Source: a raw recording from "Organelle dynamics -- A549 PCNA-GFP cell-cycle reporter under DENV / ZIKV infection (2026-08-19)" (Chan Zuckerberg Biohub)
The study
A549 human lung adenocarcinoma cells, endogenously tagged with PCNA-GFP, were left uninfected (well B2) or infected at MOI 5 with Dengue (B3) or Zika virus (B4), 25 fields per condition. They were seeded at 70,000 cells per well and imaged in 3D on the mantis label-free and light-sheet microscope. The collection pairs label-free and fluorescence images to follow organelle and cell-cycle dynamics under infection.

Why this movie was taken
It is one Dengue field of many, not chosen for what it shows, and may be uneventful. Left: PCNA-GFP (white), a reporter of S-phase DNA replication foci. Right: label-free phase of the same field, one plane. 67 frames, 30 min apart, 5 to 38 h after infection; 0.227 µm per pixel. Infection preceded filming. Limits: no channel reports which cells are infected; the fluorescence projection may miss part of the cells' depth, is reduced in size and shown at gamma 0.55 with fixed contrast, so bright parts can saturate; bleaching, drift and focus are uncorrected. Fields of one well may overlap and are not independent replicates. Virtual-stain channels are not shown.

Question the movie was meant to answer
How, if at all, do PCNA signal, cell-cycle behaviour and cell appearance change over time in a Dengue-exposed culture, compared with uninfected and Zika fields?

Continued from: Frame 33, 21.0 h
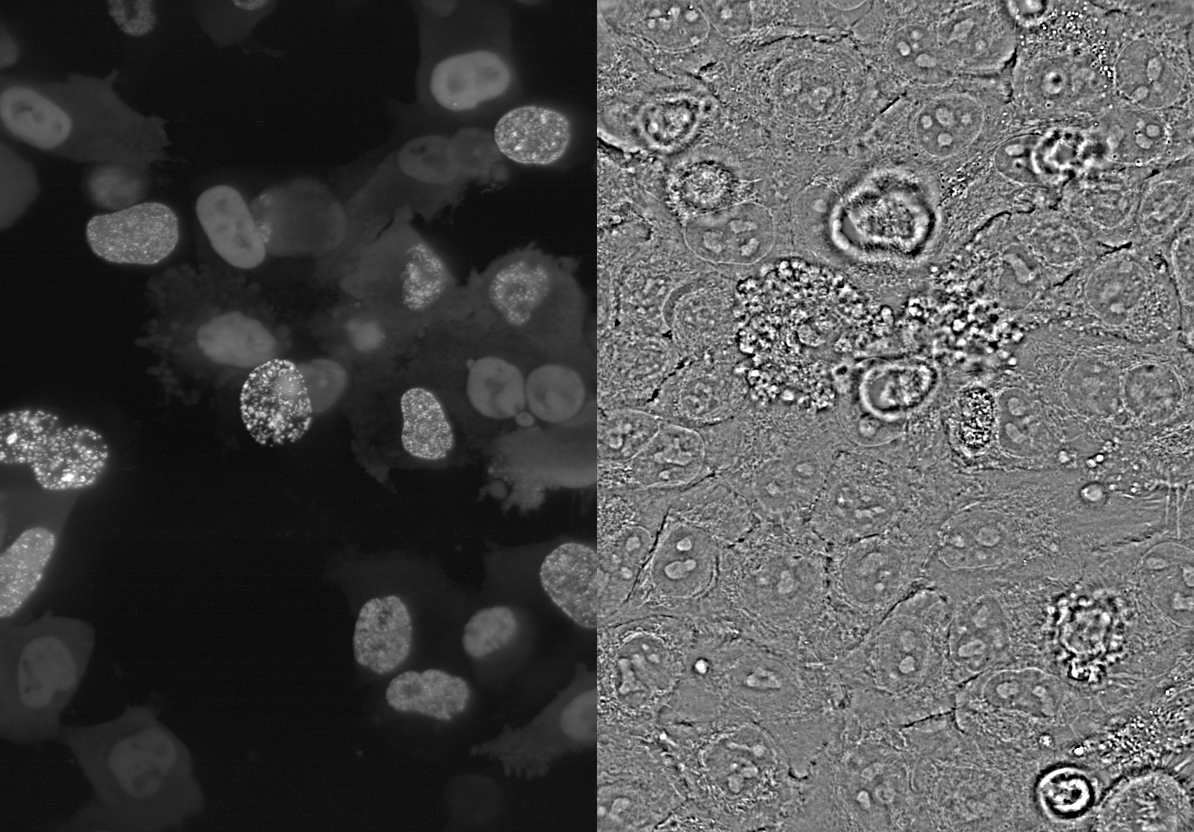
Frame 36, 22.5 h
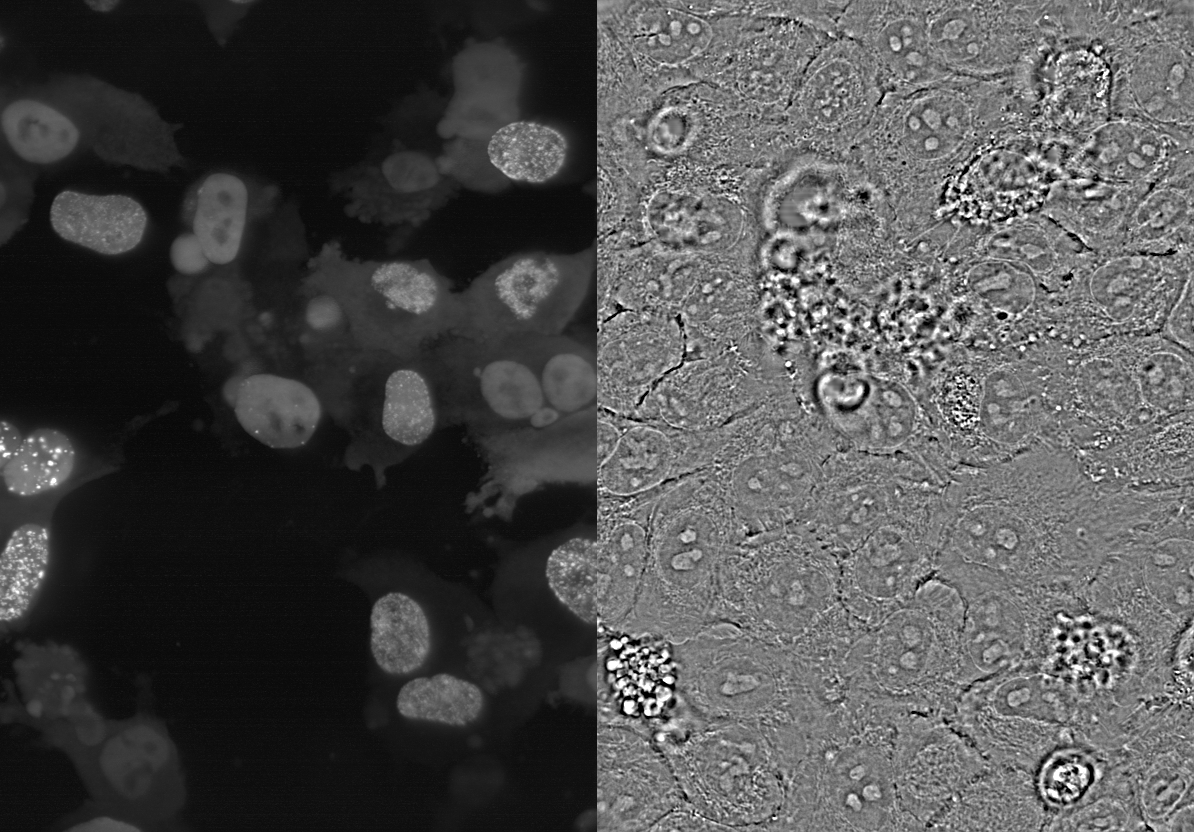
Replication finishes in one cell, and another enters mitosis, while neighbours die around them. The nucleus below the dying pair concentrates PCNA into fewer, larger foci, many along its edge, by 22.0 h, with little between them. By 22.5 h only a few specks remain and the nucleoplasm is smooth and bright, so clamps have probably been unloaded into the soluble pool as late heterochromatin was completed. Having fired at 8.0 h, it took about 14.5 h. The left-edge pair follows more slowly, and the elongated nucleus below it, almost without foci from about 20.5 h, regains bright clusters by 22.5 h, as if pausing before its late replication wave.

The smooth upper-right nucleus, about two hours into G2, turns grainy at 22.0 h, as condensing chromatin would make it. By 22.5 h its PCNA fills a pinched, blebbing cell, so it is probably dividing.

The left central dying cell shrinks its nucleus by 21.5 h and loses nuclear PCNA into a cell-wide haze by 22.0 h; the lower-right blebbing cell does so by 21.5 h. At lower left, a smooth, dim cell, probably one of the 17.0 h daughters, blebs at 22.0 h, suggesting death in G1. At upper right, a dim nucleus sits in a newly blebbing cell by 22.5 h. Death is now dispersed, weakening a purely local explanation.

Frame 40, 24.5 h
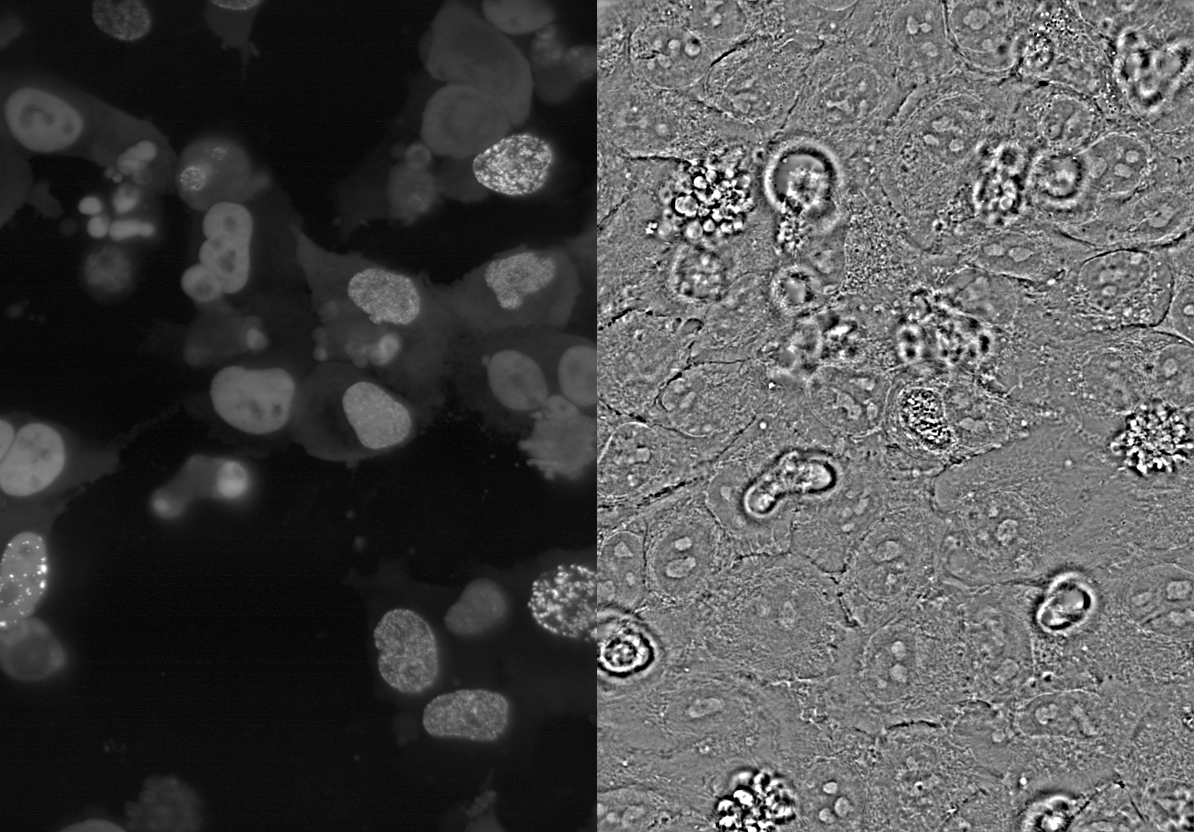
Cell death accelerates while surviving cells still finish S phase. At upper left, a nucleus with fine replication foci becomes angular at 24.0 h as its cytoplasm turns granular. By 24.5 h it has broken into compact PCNA-bright bodies inside a blebbing cell, consistent with apoptotic nuclear fragmentation. Cells can therefore die from S phase as well as outside it. At lower left, the dim neighbour of the cell that blebbed at 22.0 h collapses by 23.0 h; the two are probably the 17.0 h sisters. Sisters often die close together in other systems, having inherited similar protein levels, though shared infection could do the same. A flat right-hand cell retracts and blebs at 24.5 h.

The left-edge pair loses its late-S clusters by 23.0 h. It has carried foci since filming began, so its S phase lasted at least 17.5 h. The nucleus below it is reduced to a few large foci, and the upper-right nucleus coarsens. The upper-right mitotic cell is two daughters separated by a cleft at 23.0 h. They spread by 24.5 h with PCNA still throughout the cytoplasm and only faint nuclei, as in earlier daughters here, so a tagged cell can still divide amid the deaths. Infection status remains unknown.

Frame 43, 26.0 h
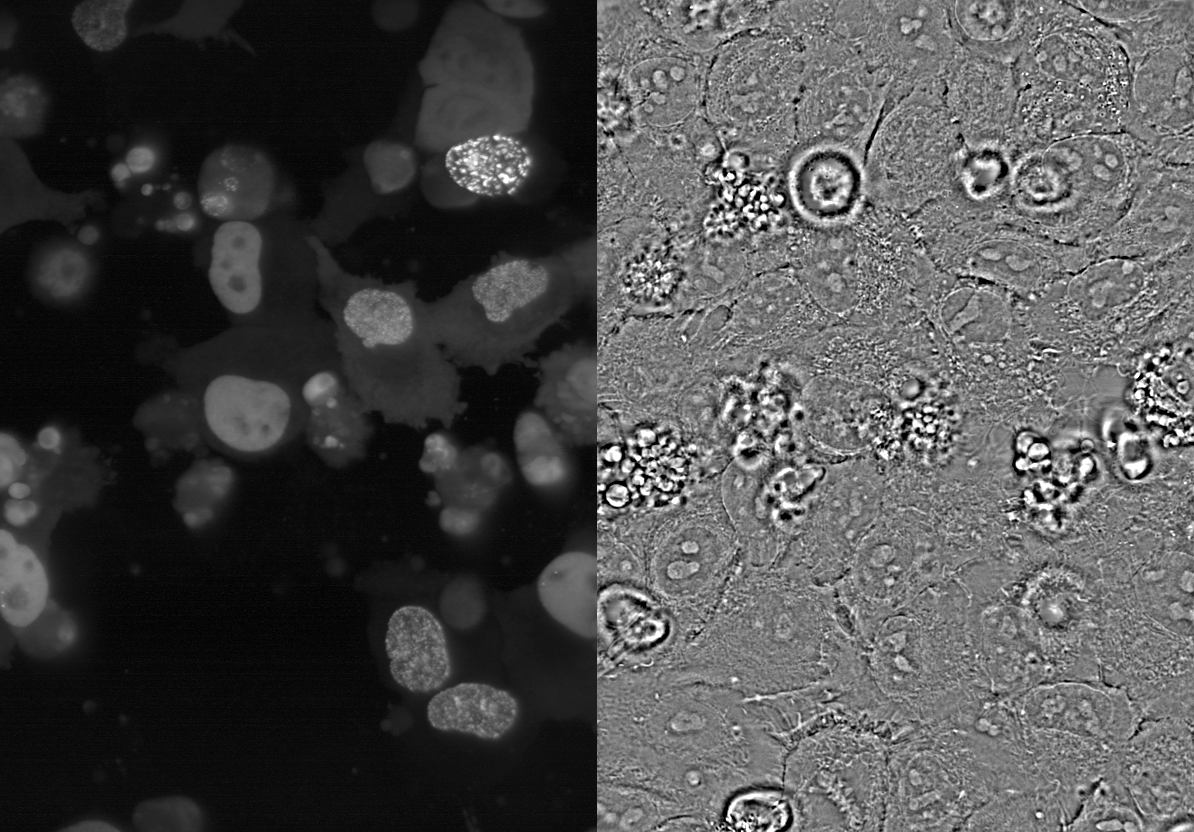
The split between dying and cycling cells widens, and death now takes cells that have finished replication. The left-edge pair, smooth and G2-like since 23.0 h, contracts and blebs at 25.5 h and is broken into PCNA-bright bodies by 26.0 h. At upper left, a smooth nucleus collapses in a blebbing cell by 25.0–25.5 h. Right of centre, a finely textured, replicating nucleus is intact at 25.0 h, compacted at 25.5 h and fragmented by 26.0 h. That speed fits caspase-driven apoptosis, and no single cycle phase appears to be required. Near the right edge, two PCNA-filled bodies lie side by side by 25.0 h where one cell was blebbing at 24.5 h. Of the two smooth nuclei above them, one fades from 25.0 h and the other collapses in a blebbing cell by 26.0 h.

Survivors still complete S phase: the left-edge nucleus loses its last large foci by 25.0 h, having carried foci through most of at least 19.5 h of filming, and the lower-right one goes from dense clusters at 25.0 h to smooth PCNA by 26.0 h. Near the top, a cell without detectable tag is in anaphase at 25.5 h and flat again by 26.0 h. Death is so far concentrated in cells with visible tag. Dengue could be driving it, but this field alone cannot show it.

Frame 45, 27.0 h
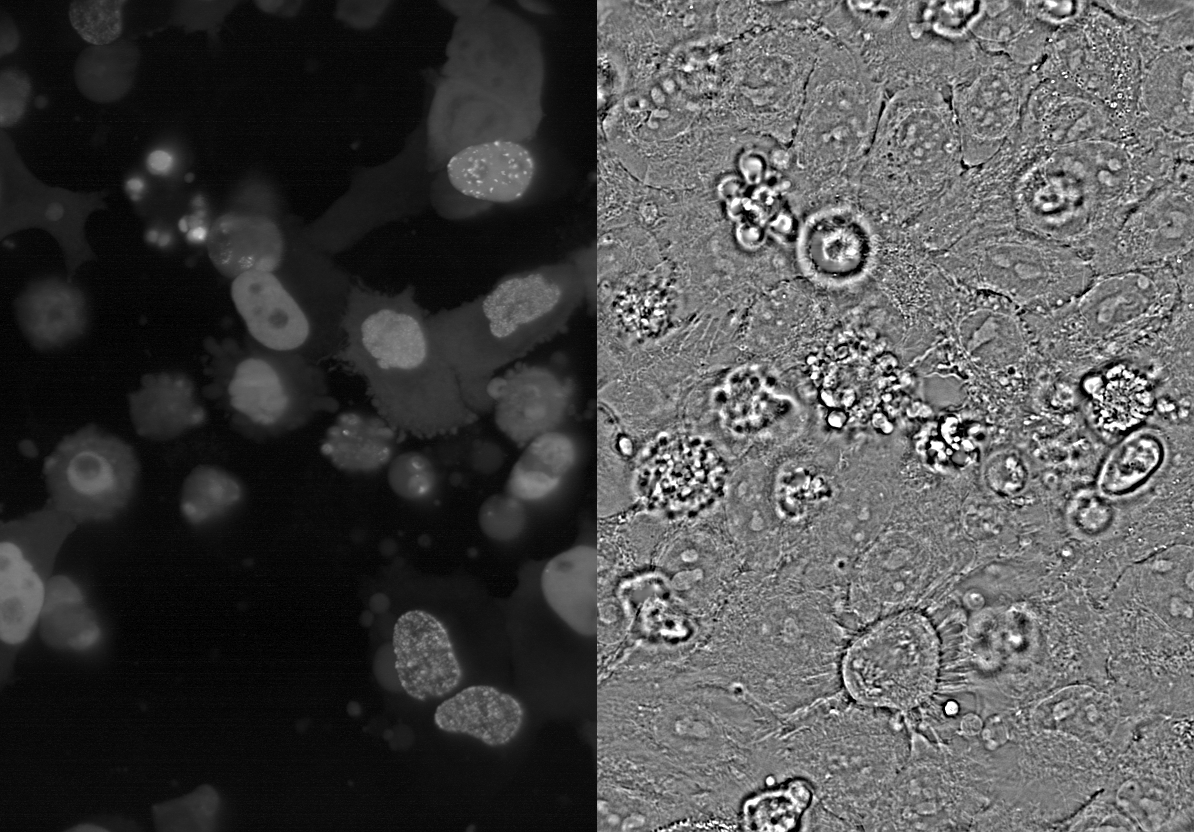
Death catches a cell that had completed S phase about four hours earlier. The large central nucleus, smooth and probably in G2 since 22.5 h, is still intact at 26.5 h, but by 27.0 h it has contracted inside a blebbing, granular cell. No mitosis preceded this, so death struck between replication and division. Apoptosis is likely, whether from Dengue or another stress. The fragmented corpse right of centre breaks into scattered blebs by 26.5 h and separate rounded bodies by 27.0 h, consistent with apoptotic bodies forming.

The upper-right nucleus is finishing replication: its dense, large clusters thin at 26.5 h to sparse foci over smooth nucleoplasm by 27.0 h, as clamps are probably released. The two lower-right nuclei remain finely speckled and stay in S phase.

Below centre, a cell without detectable PCNA-GFP abruptly pulls inward at 27.0 h, leaving retraction fibres. It may be rounding for mitosis, but no chromosome plate is clear, so early detachment or death remains possible.

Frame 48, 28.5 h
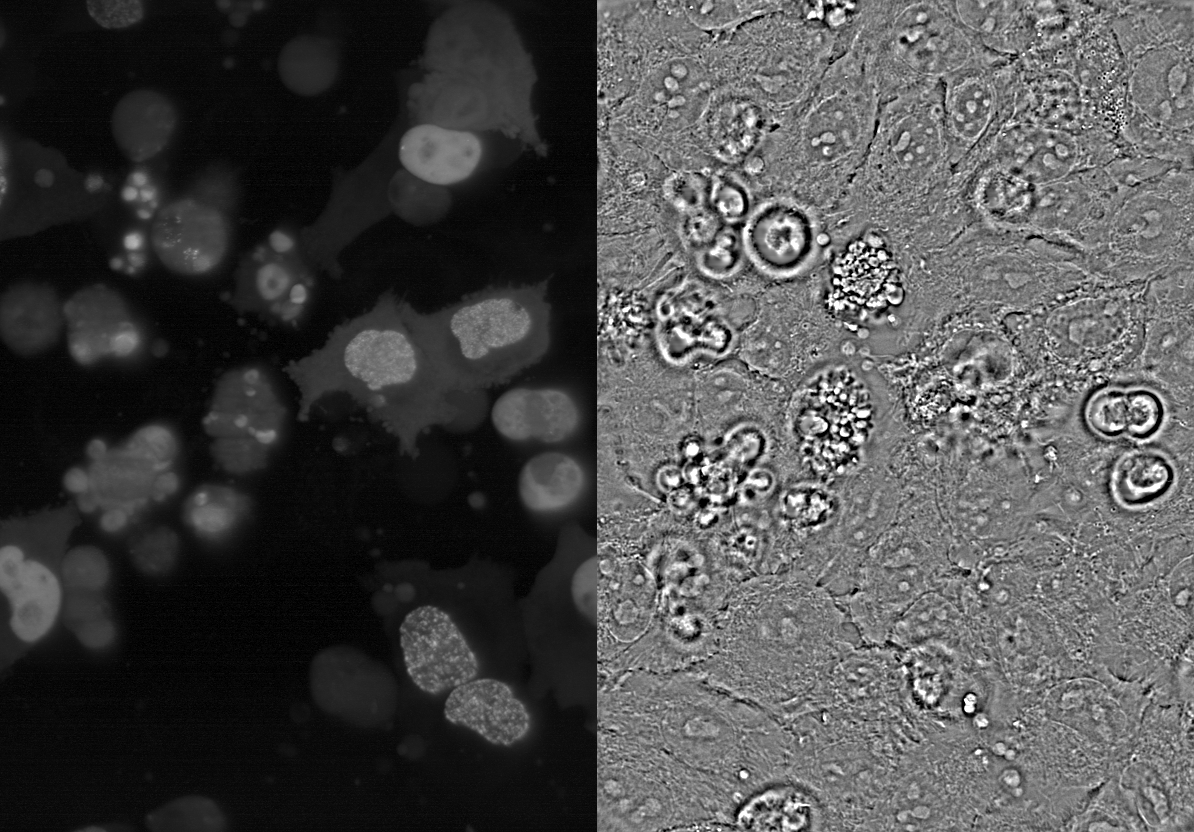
Completing S phase and dying continue side by side. The upper-right nucleus finishes replicating: its sparse foci condense to fewer large ones at 27.5 h, leave specks at 28.0 h and are gone by 28.5 h, as clamps are presumably unloaded for G2. It first showed foci at about 13.0 h, so its S phase took about 15.5 h. The left of the two right-of-centre nuclei, replicating since about 20.5 h, loses contrast in its foci around 26.5–27.5 h but is finely speckled again by 28.5 h, so it is still in S phase, and the lower-right pair coarsens slightly while still replicating.

The smooth central nucleus, intact at 27.5 h, contracts in a granular, blebbing cell by 28.0 h and is broken into PCNA-bright bodies by 28.5 h. It has shown no foci since filming began, so it probably died in G1 or quiescence, unlike its neighbour, which had left S phase at 22.5 h, began collapsing at 27.0 h and has lost its nuclear outline by 27.5 h. This speed fits apoptosis in both. The right-hand two-lobed cell resembles division at 28.5 h, but it was already granular and blebbing, so a swelling corpse is likelier.

The retracted untagged cell is no longer contracted by 27.5 h, so it may have respread or divided, though detachment is possible. Dengue's role remains unproven.

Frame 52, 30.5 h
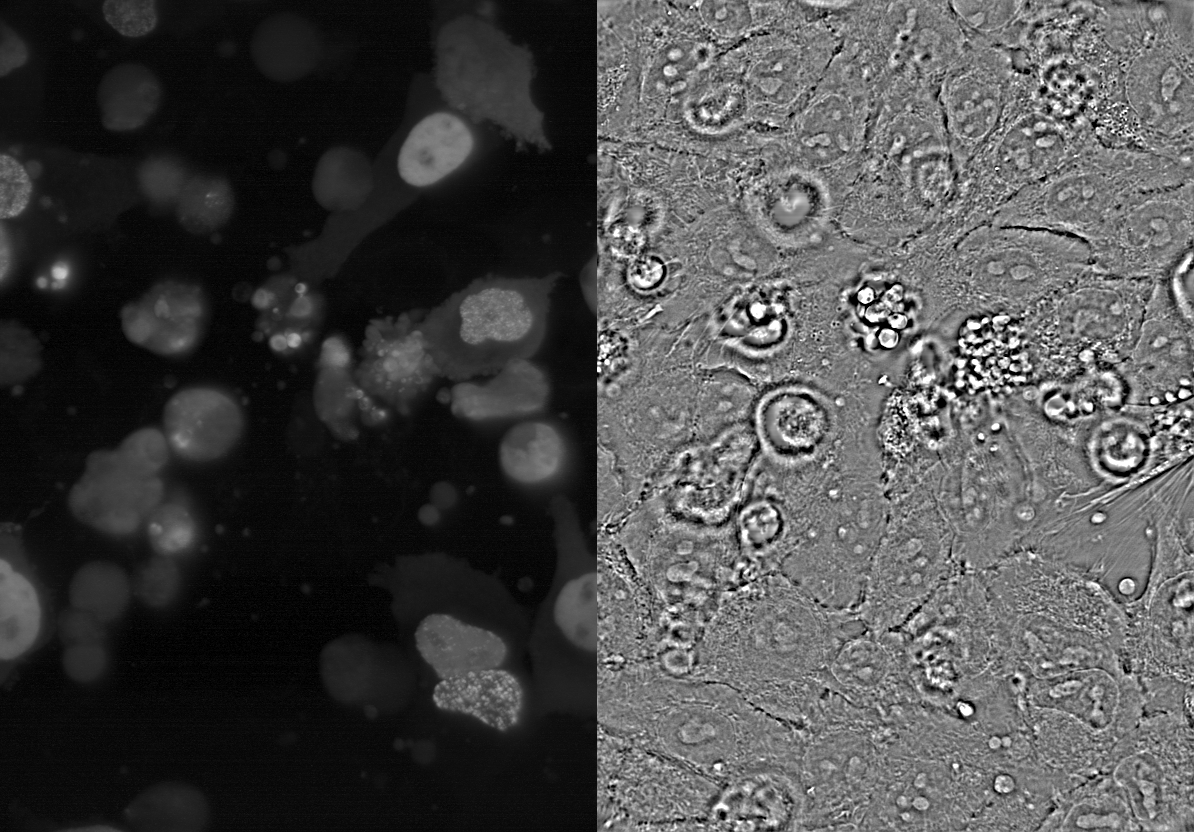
Death now takes one of the two right-of-centre cells while it is replicating. Its nucleus is still finely speckled at 29.0 h as the cell edge begins to retract; by 29.5 h it has contracted within a blebbing cell, and by 30.0 h PCNA is breaking into granular bodies. Apoptosis is likely. Its neighbour remains speckled and in S phase, so even adjacent replicating cells differ in fate.

The earlier central corpse erupts into blebs at 29.0 h, then becomes a smooth, PCNA-filled sphere by 30.0 h, consistent with swelling towards secondary necrosis. The two-lobed right-hand body turns irregular without forming daughters, supporting the corpse reading.

In the lower-right pair, the upper nucleus loses most foci by 29.5 h while the lower, touching it, keeps sharp coarse ones, so a field-wide loss of focus is not the reason. It may be leaving S phase or pausing between replication waves. The upper-right G2 nucleus stays intact. At lower left, a cell without detectable tag rounds at 30.0 h with condensed chromosomes and is flat again by 30.5 h, consistent with division. At the right edge, an untagged cell retracts by 30.5 h, leaving fibres; its fate is unclear. Dengue remains only one possible cause.

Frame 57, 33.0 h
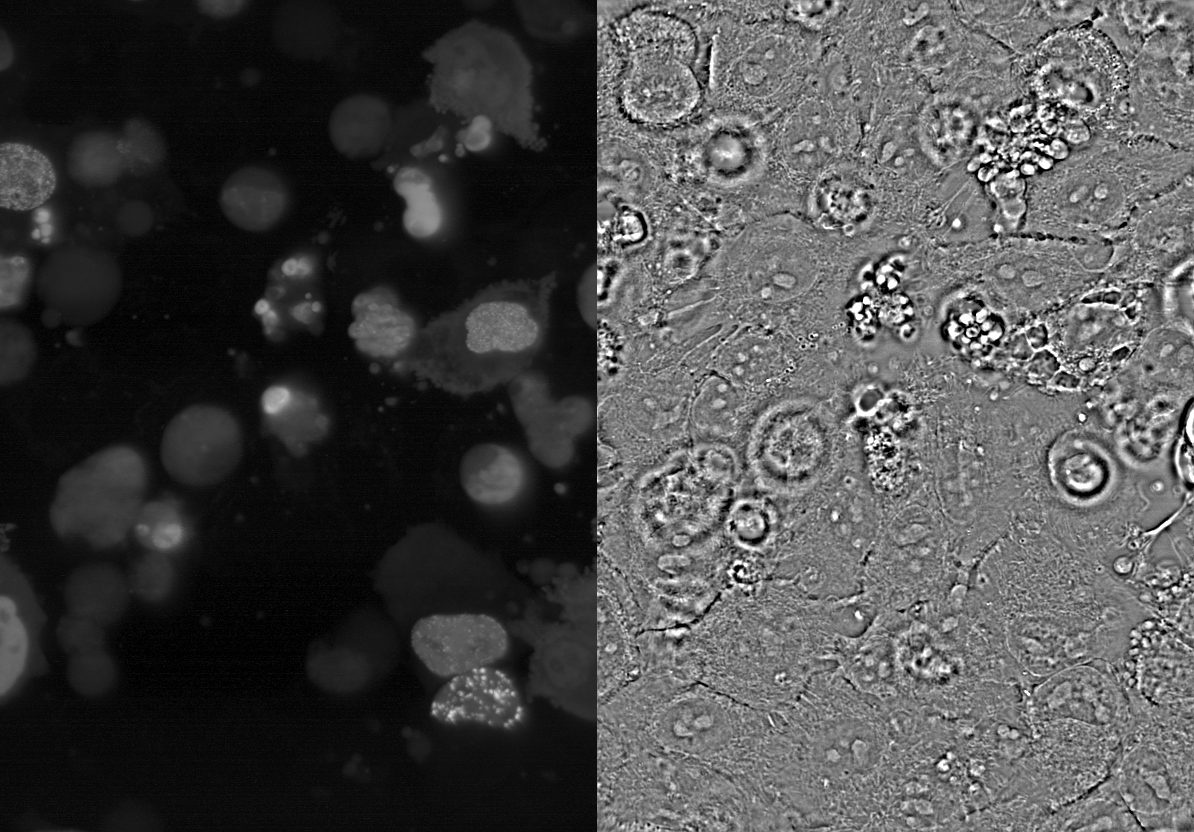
A cell that finished replication is again killed before it can divide, while another manages mitosis. The upper-right nucleus, smooth and G2-like since 28.5 h, is intact at 32.5 h, but by 33.0 h it has collapsed into a compact two-lobed body while its cell breaks into blebs, with no mitosis in between. About four hours in G2 followed by collapse within 30 min suggests an abrupt, apoptosis-like execution, though the trigger is unseen.

The right-edge nucleus, smooth since 26.0 h, has the other fate. It is intact at 31.0 h; at 31.5 h the cell is a smooth sphere filled with PCNA, as expected once the envelope opens, and by 32.5–33.0 h it respreads with blebbing margins around a faint new nucleus. This is probably a division after about 5.5 h in G2, although its sister lies out of view.

The surviving right-of-centre cell keeps fine foci, yet large clear compartments appear around its nucleus by 32.0 h and persist. They are probably vacuoles, or gaps left by retraction. Cytoplasmic stress can thus precede any loss of replication foci.

The lower-right nucleus consolidates its foci into fewer, brighter clusters, advancing to late S, while its partner turns nearly smooth with scattered specks. An untagged upper-left cell is pinched in two at 33.0 h, probably in cytokinesis.

